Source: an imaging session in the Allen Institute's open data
# More glutamate does not always mean more firing in one layer 2 neuron of visual cortex

A cortical neuron is usually known only by its spikes. In this session the input to one neuron in mouse primary visual cortex was watched too, at 149 sites on its dendrites, and input and output often disagreed. When the mouse ran, these sites received slightly more glutamate, yet under most stimuli the cell fired about half as often. Two sets of gratings that delivered similar amounts of glutamate differed six- to eightfold in how often they made it fire.

One event raised input and output together. When a long-standing grating suddenly rotated, the glutamate response was twice as strong as usual, with the largest gains at synapses that already preferred the new orientation. The experiment was built to find signals that compare movement with vision. This boost needed no running, and freezing the grating under a running mouse did nothing detectable.

All measurements below come from one neuron in one mouse. Results from other work and guesses are marked as such.

## The neuron and the experiment

Pyramidal neurons of layers 2 and 3 collect thousands of excitatory synapses from layer 4, from their neighbours and from distant areas. Each synapse reports the activity of another cell by releasing glutamate. The receiving neuron weighs these reports against inhibition and fires only occasionally. Predictive theories propose that some of these neurons signal the difference between what the animal sees and what its own movement led it to expect.

The neuron studied here, presumably pyramidal, lay about 140 µm below the surface of the left visual cortex in a 16-week-old wild-type male. It carried two fluorescent sensors. A green one, iGluSnFR4f, reported glutamate arriving at its membrane. A red one, RCaMP3, reported the calcium that enters when the cell fires. A fast two-photon microscope followed the cell body, or soma, and nearby dendrites in two planes more than 100 times a second for 72 minutes.

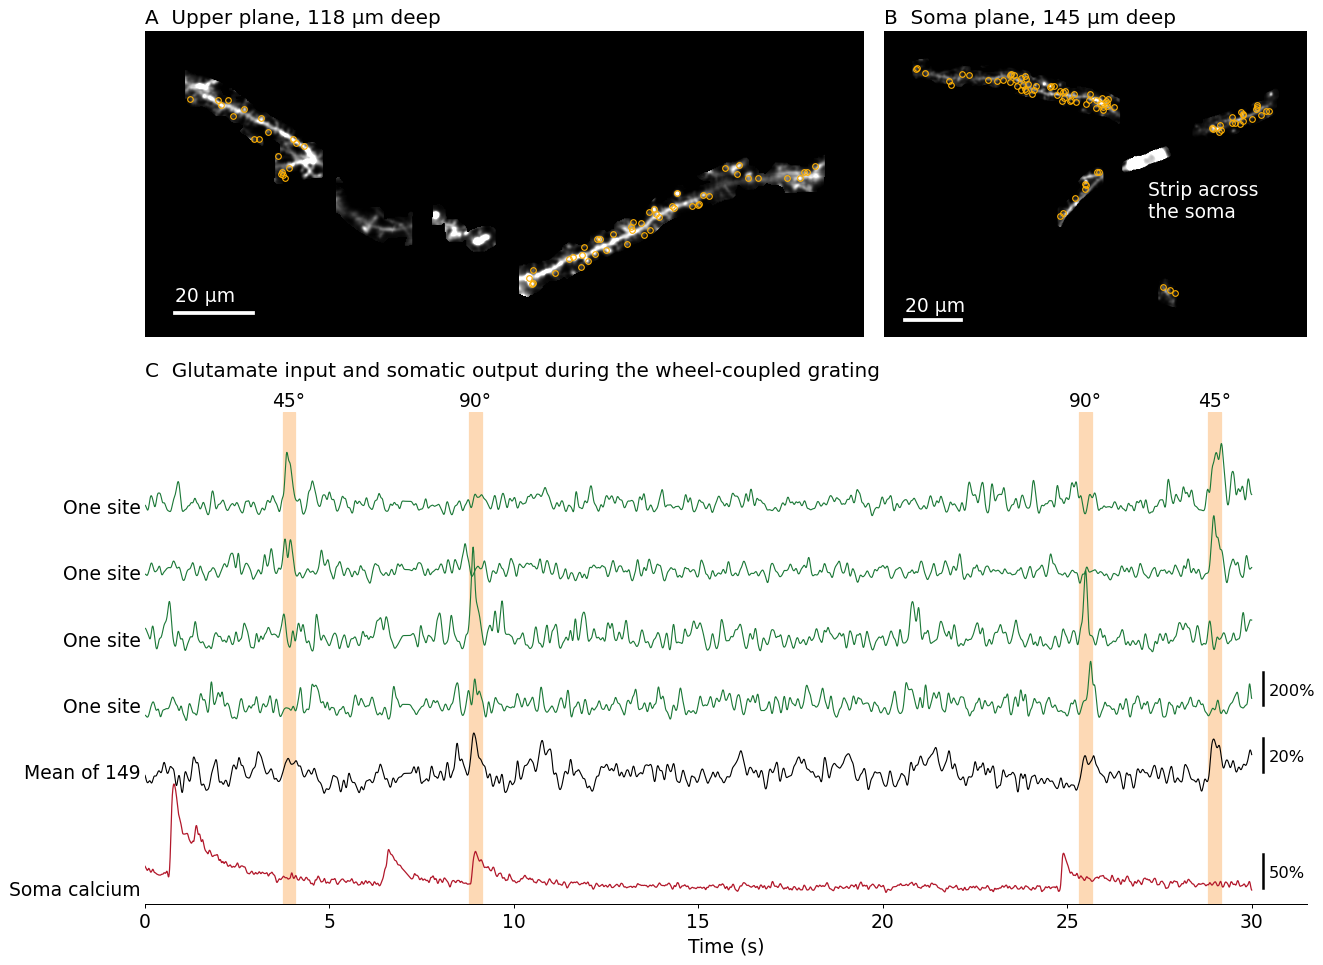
The circles mark 149 release sites, each probably one synapse or a few, on six stretches of dendrite that shared the soma's calcium signals. Sites that seemed to belong to other labelled cells are left out, though some may remain, since only about two thirds showed the soma's calcium individually. The traces show two sites that favour a 45° grating and two that favour 90°, above the mean of all sites and the soma. The soma produced 668 calcium events, about nine a minute, each presumably a spike or a short burst. Glutamate responses are given as percentages of resting fluorescence, with standard errors. “Mean input” is the average of all 149 sites.

The head-fixed mouse was free to run on a disc, and did so for a third of the session. It first saw a random series of brief gratings drifting in 14 directions, mixed with occasional blank and stationary trials. Then, for 26 minutes, a vertical grating moved only when the wheel turned. This coupling was broken 140 times for 0.35 seconds: the grating halted, went blank, or was replaced by one drifting at 45° or 90°. The random series was then repeated. Last came a rapid series of gratings without gaps, repeated vertical gratings, a replay of prerecorded motion that ignored the wheel, a noise movie and small patches for mapping receptive fields.

## A rare rotation doubles the input and keeps its pattern

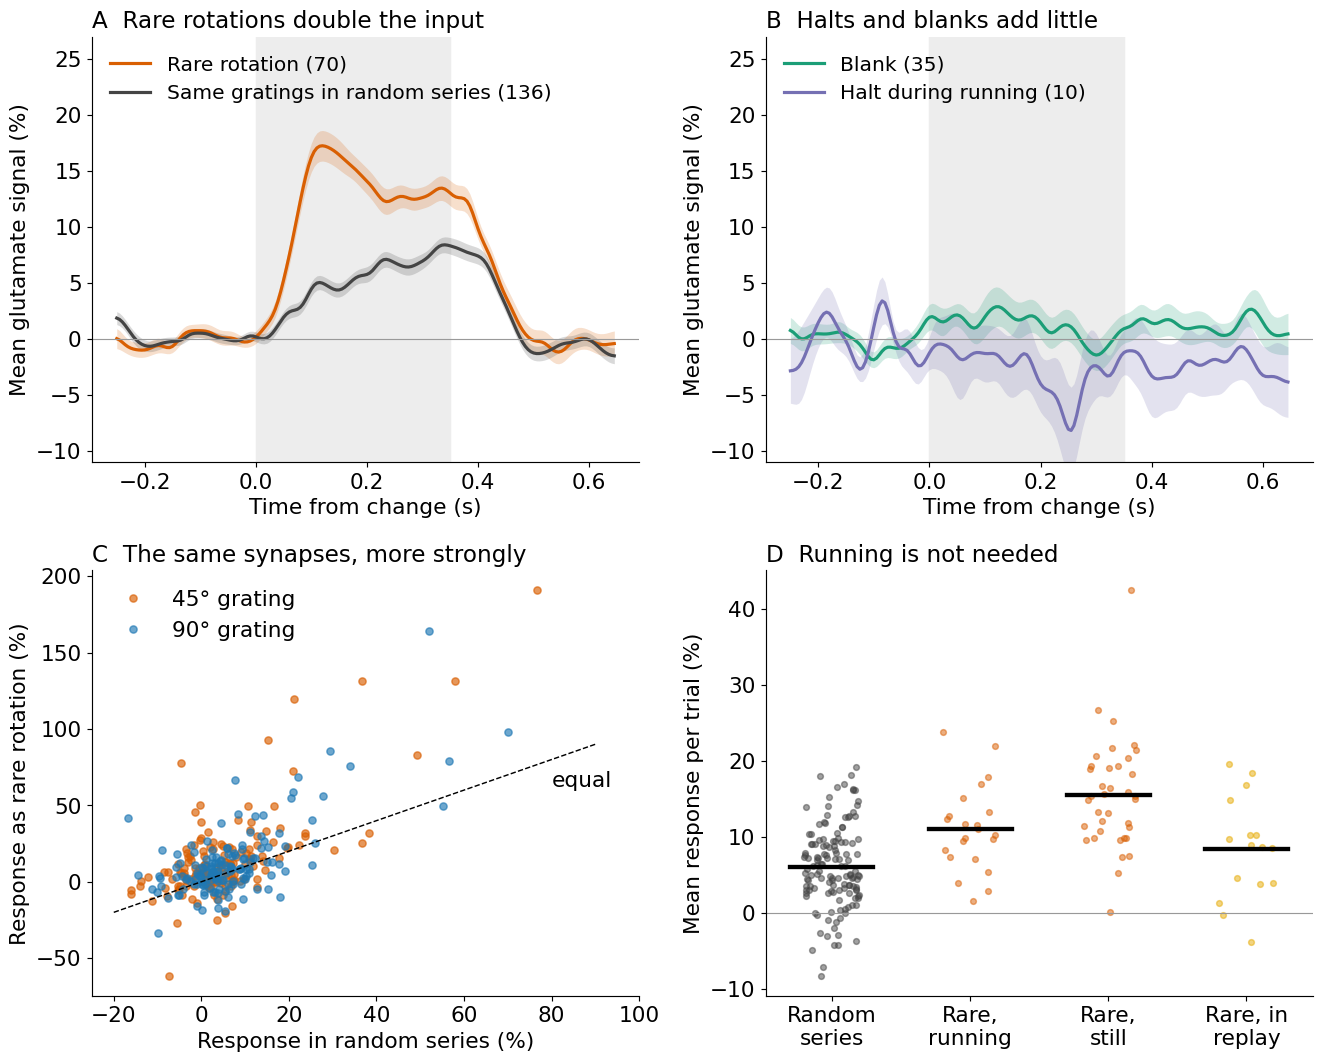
In the random series, the 45° and 90° gratings raised mean input by 6.1 ± 0.5%. As rare interruptions of the vertical grating, the same two stimuli raised it by 13.8 ± 0.8% (panel A). The boost appeared in both planes and on five of the six stretches of dendrite. It remained on trials in which the soma stayed silent, so it was not a by-product of the cell's own firing.

The extra glutamate came at once. Input reached half its peak about 70 ms after the rotation. Between 60 and 160 ms it averaged 15%, against 4% in the random series, where it climbed slowly throughout the stimulus. By the end of the stimulus the gap had narrowed to 13% against 7.5%.

The pattern of input still identified the grating (panel C). Across sites, the response to each rare rotation resembled the response to that same grating in the random series, with correlations of about 0.7. It hardly resembled the response to the other grating (about 0.2). Twenty-seven sites responded significantly more to at least one rotation, and only two responded less. The 15 most boosted sites, a tenth of the total, supplied about 55% of the extra glutamate signal on trials not used to pick them.

The boost was not confined to synapses that preferred the new orientation. Those sites, about 30 for each grating, gained most, rising from 18% to 33%, but they supplied only a little over a third of the extra signal. Sites tuned more than 45° away rose from 4% to 11%, and untuned sites from 2% to 6%. Some of this weaker signal may be glutamate spreading from nearby synapses.

The soma followed. It fired on 19 of 70 rare rotations (27%), compared with 12 of 136 presentations in the random series (9%). Part of that gap is background firing, which filled 7% of equally long moments between interruptions but was absent on blank trials of the random series.

The neuron therefore received a stronger description of what was on the screen, together with a smaller, widespread rise. Other work has found that unexpected stimuli preferentially boost the layer 2/3 neurons most selective for them (Furutachi and colleagues, Nature, 2024). The boost arriving at this cell was less exclusive, since weakly driven sites gained at least as much in proportion. It probably reflects stronger firing of the neurons upstream, or fuller release from their terminals.

## Halts go unanswered, and rotations need no running

If these inputs signalled motion that running predicted but that failed to come, they should respond when the grating freezes under a running mouse. Such halts are known to excite some layer 2/3 neurons, although ordinary preferences for slow motion may explain part of that response (Muzzu and Saleem, Cell Reports, 2021).

Halts did nothing detectable here (panel B). On the ten that occurred while the wheel was turning, mean input changed by −2.6 ± 2.3%. No site responded significantly, and the soma never fired. Ten trials could hide a few responsive synapses, but they exclude a rise like that caused by rotations. Blanks changed mean input by only 1.1 ± 1.2%, although three sites did respond to them.

Rotations, for their part, needed no movement (panel D). They raised input by 15.5 ± 1.2% when the mouse was still and by 11.1 ± 1.2% when it ran. The soma differed more, firing on about 40% of rotations at rest and on at most a tenth during running. The mouse ran mostly early in the block, so these differences could partly reflect time. They do not rule out a movement error of the opposite kind: a rotation also sets the grating drifting, and a signal for motion that the mouse did not cause would be largest at rest too.

During the replay, when the grating ignored the wheel, 16 rotations raised input by only 8.5 ± 1.7%, significantly less than under coupling. Control over the scene might therefore matter. However, the replay came much later, and its grating moved almost constantly, whereas the coupled grating stood still about half the time. The simpler reading is that these inputs respond most when a new pattern breaks into a quiet scene.

## Rested inputs respond more strongly

The inputs carried a memory of the last second or two. When one vertical grating was repeated at irregular intervals, mean input during the grating was about 3 percentage points higher after a 1.5-second gap than after a 0.15-second gap. In the random series, a grating that followed a blank trial evoked 7.9%, against 5.9% after another grating.

Each random series also opened with large responses. The first four gratings of the session evoked 17% on average, as much as a rare rotation, although the very first supplied almost half of that. The first four after the long vertical grating evoked 12%, about twice the usual response. These are very few trials, and a first grating is novel as well as rested.

Adaptation, in the upstream cells or at their terminals, is the probable mechanism. The random series stimulates the inputs every 0.7 seconds and would keep them partly depressed. A standing vertical grating would let most of them recover, so that they answer a rotation at full strength. This would explain why the boost is immediate, widespread and largest at the sites the new grating drives best.

The account is not proven. Responses to a rotation did not grow reliably with the time since its last appearance, which ranged from under two seconds to over two minutes. Nor did 26 minutes of vertical stripes leave a lasting depression: the response to vertical gratings was about as large afterwards as before.

Rotations also emerged from another grating, whereas gratings in the random series emerged from a blank screen. That alone does not seem to be enough. In the rapid series, 22 direct switches from vertical to 45° or 90° left input about 6% above its level on a blank screen, an ordinary response. This session cannot divide the boost between recovery and true surprise.

## Running adds a little glutamate but quiets the cell

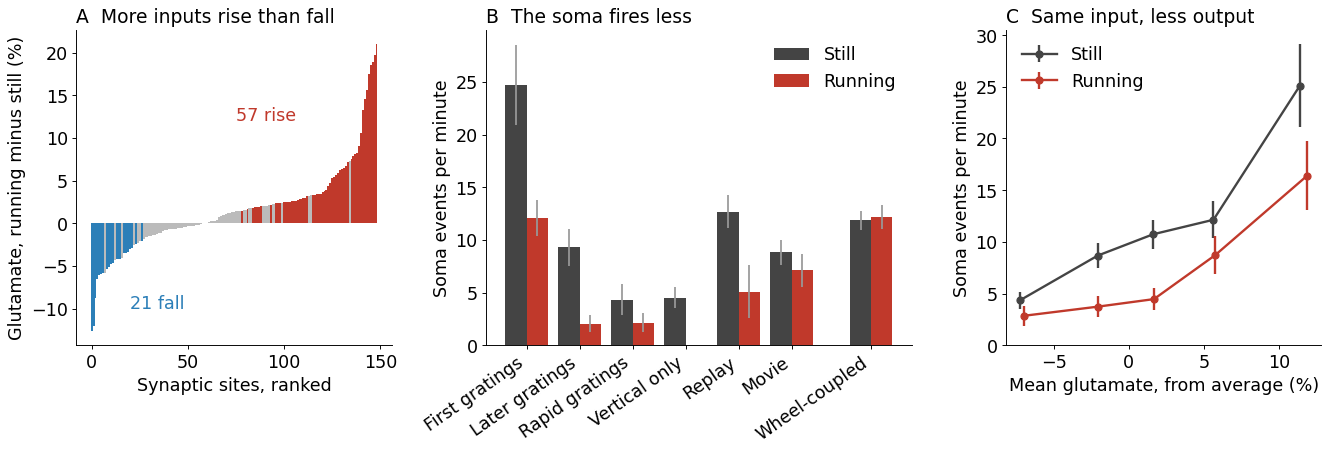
During the random gratings and the movie, running raised glutamate at 57 sites and lowered it at 21 (panel A). Mean input rose by only 1 to 2%, depending on how the resting level is defined, against about 6% for a typical grating. The same sites tended to rise or fall early and late in the session (correlation 0.56). Movement of the brain probably contributes at individual sites, because their red signals shifted partly in step. Still, most of the net rise remained after allowing for measured brain motion.

The soma did the opposite (panel B). Comparing running with stillness within the same minute, it fired at 0.54 times its resting rate (95% interval 0.38 to 0.77) when the screen was independent of the wheel. In the first grating series its rate fell from 25 to 12 events a minute. Calcium events counted separately in the dendrites fell by a similar factor, 0.48. The soma had not simply slipped out of focus.

In both states the cell fired more as mean input rose. But at each level of input it fired less during running (panel C). Near the middle of the range, it gave 10.7 events a minute at rest and 4.5 while running. At the top it gave 25 and 16.

Running usually strengthens visual responses in this part of cortex, so this neuron goes against the common pattern. Running is also known to activate the three main classes of inhibitory interneuron during visual stimulation (Pakan and colleagues, eLife, 2016). A reasonable guess is that inhibition outgrew excitation in this cell. Inhibition is invisible to a glutamate sensor, however, and a loss of excitation on unobserved dendrites could have the same effect. Arousal cannot be separated from running here.

Overall firing was not suppressed while the wheel drove the grating, when the ratio was 0.97. The visual motion that running then produced may have made up the loss. That estimate is loose (0.52 to 1.76), so the exception is only suggestive.

## The soma is selective although its pooled input barely is

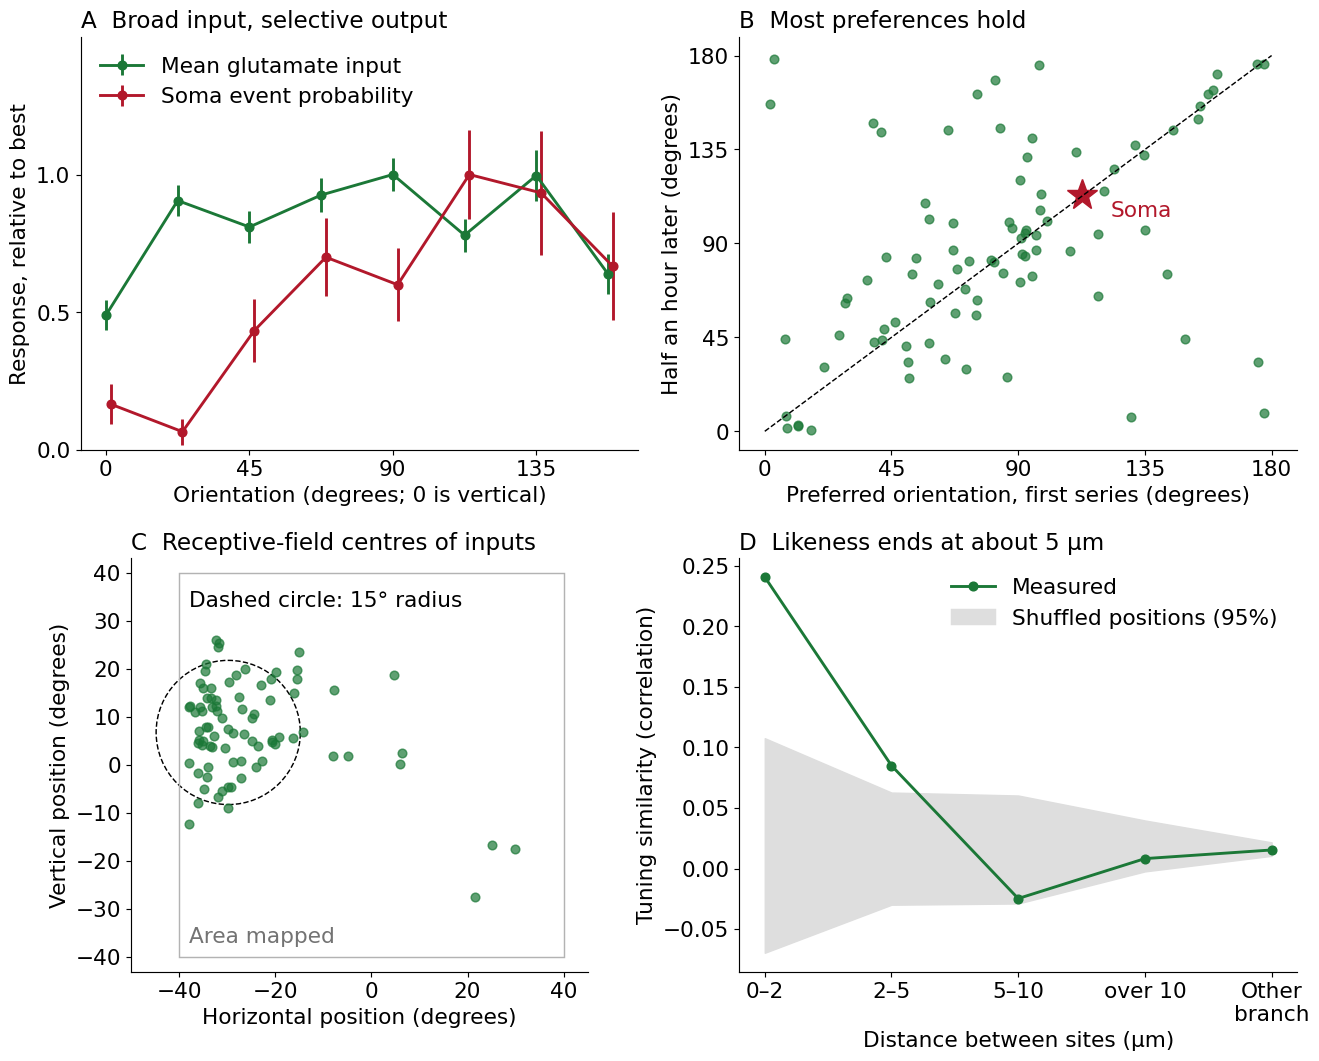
Two thirds of the sites, 99 of 149, distinguished among grating directions. On an orientation selectivity scale from 0 (none) to 1 (a single orientation), their median was 0.44. Their preferences differed so widely that mean input scored only 0.10. The soma scored 0.35 and preferred about 113°, a little off horizontal (panel A).

The soma fired on 22% of presentations at its best orientations, 112.5° and 135°, and on 2.6% at its worst, 0° and 22.5°. Mean input for these two groups was 5.6% and 4.6%. An input difference of about a fifth thus accompanied an eightfold difference in output, or about sixfold on trials not used to choose the groups. A head count of synapses would not have predicted the cell's choice either. Thirty-seven tuned sites preferred orientations within 30° of the soma's, and 37 preferred orientations more than 60° away. Input and output did agree that vertical was a poor stimulus.

From moment to moment, the sampled synapses gave only a weak warning of firing. Somatic events coincided with a brief rise in mean input of about 3%. The pattern of glutamate 30 to 130 ms beforehand distinguished an event from a quiet moment 57% of the time on held-out data, where chance is 50%. Glutamate within 50 ms of the event raised this to 67%, perhaps helped by calcium signal leaking into the green channel.

A spike threshold can magnify small differences in input, and it probably supplies part of the sharpening. It cannot easily explain why 22.5° and 112.5° delivered about equal glutamate but such different firing. The deciding synapses may lie elsewhere, since these sites are a small sample of thousands. They may also be electrically stronger, which glutamate release does not reveal, or be opposed by tuned inhibition.

## Inputs agree on location, but neighbours share little else

The inputs agreed much better about where to look. Eighty-three sites had a measurable receptive field, and 62 of these were centred within 15° of one point (panel C). The soma looked there too. It fired on 10% of patches shown near that point and on 1.7% of patches elsewhere. The cluster lay at the edge of the mapped area, so its true spread may be wider.

Six sites were centred more than 30° away, including two with clear fields about 60° away. They may receive long-range axons that report distant parts of the scene, although two of the six lacked the soma's calcium signal and could belong to other cells.

Along the dendrite there was little order (panel D). Tuning curves of sites less than 2 µm apart correlated at 0.24, and those 2 to 5 µm apart at 0.09. Beyond 5 µm, sites on one branch were no more alike than sites on different branches. Depth made no evident difference: about two thirds of sites were tuned in each plane.

Earlier work describes local clusters of similar orientation preference in ferret visual cortex, but mainly of overlapping receptive fields in mice (summarised by Kirchner and Gjorgjieva, Nature Communications, 2021). The short-range likeness here could be a real cluster, such as one axon making two contacts. It could equally be light or glutamate spreading between neighbours. In either case, whole branches were not devoted to one orientation.

## Orientation preference outlasts changes in responsiveness

The two random series began 32 minutes apart. Among 88 sites tuned in the first, preferred orientation moved by a median of 13°, compared with 42° for randomly paired sites (panel B of the last figure). The soma preferred about 113° both times.

Finer features did not hold. A site's bias between opposite directions of drift was moderately repeatable within a series, with correlations of 0.34 to 0.47, but barely so between series (0.10 to 0.18). Several strong inputs also responded at a different moment in the grating's cycle. A shift in gaze could do this without any synapse changing, because it alters which stripe first falls on a receptive field. Eye position was not available to test that guess.

The soma's responsiveness changed most. It answered 17% of gratings in the first series and 7% in the second, while the mean input response stayed near 6%. Fading of the calcium sensor may hide some late events, since the soma's resting fluorescence fell by 38% between the two series and its typical event shrank by a third. Yet later activity could still be seen to rise. With the mouse still, the cell went from 4.5 events a minute under repeated vertical flashes to 12.7 under the continuous motion of the replay that followed.

Stable wiring probably fixes which place and orientation this neuron represents. How strongly its inputs respond depends on what they have recently seen. Whether the cell then fires depends on something more, which changes with running and apparently over tens of minutes, and which the mean glutamate on these dendrites does not reveal.

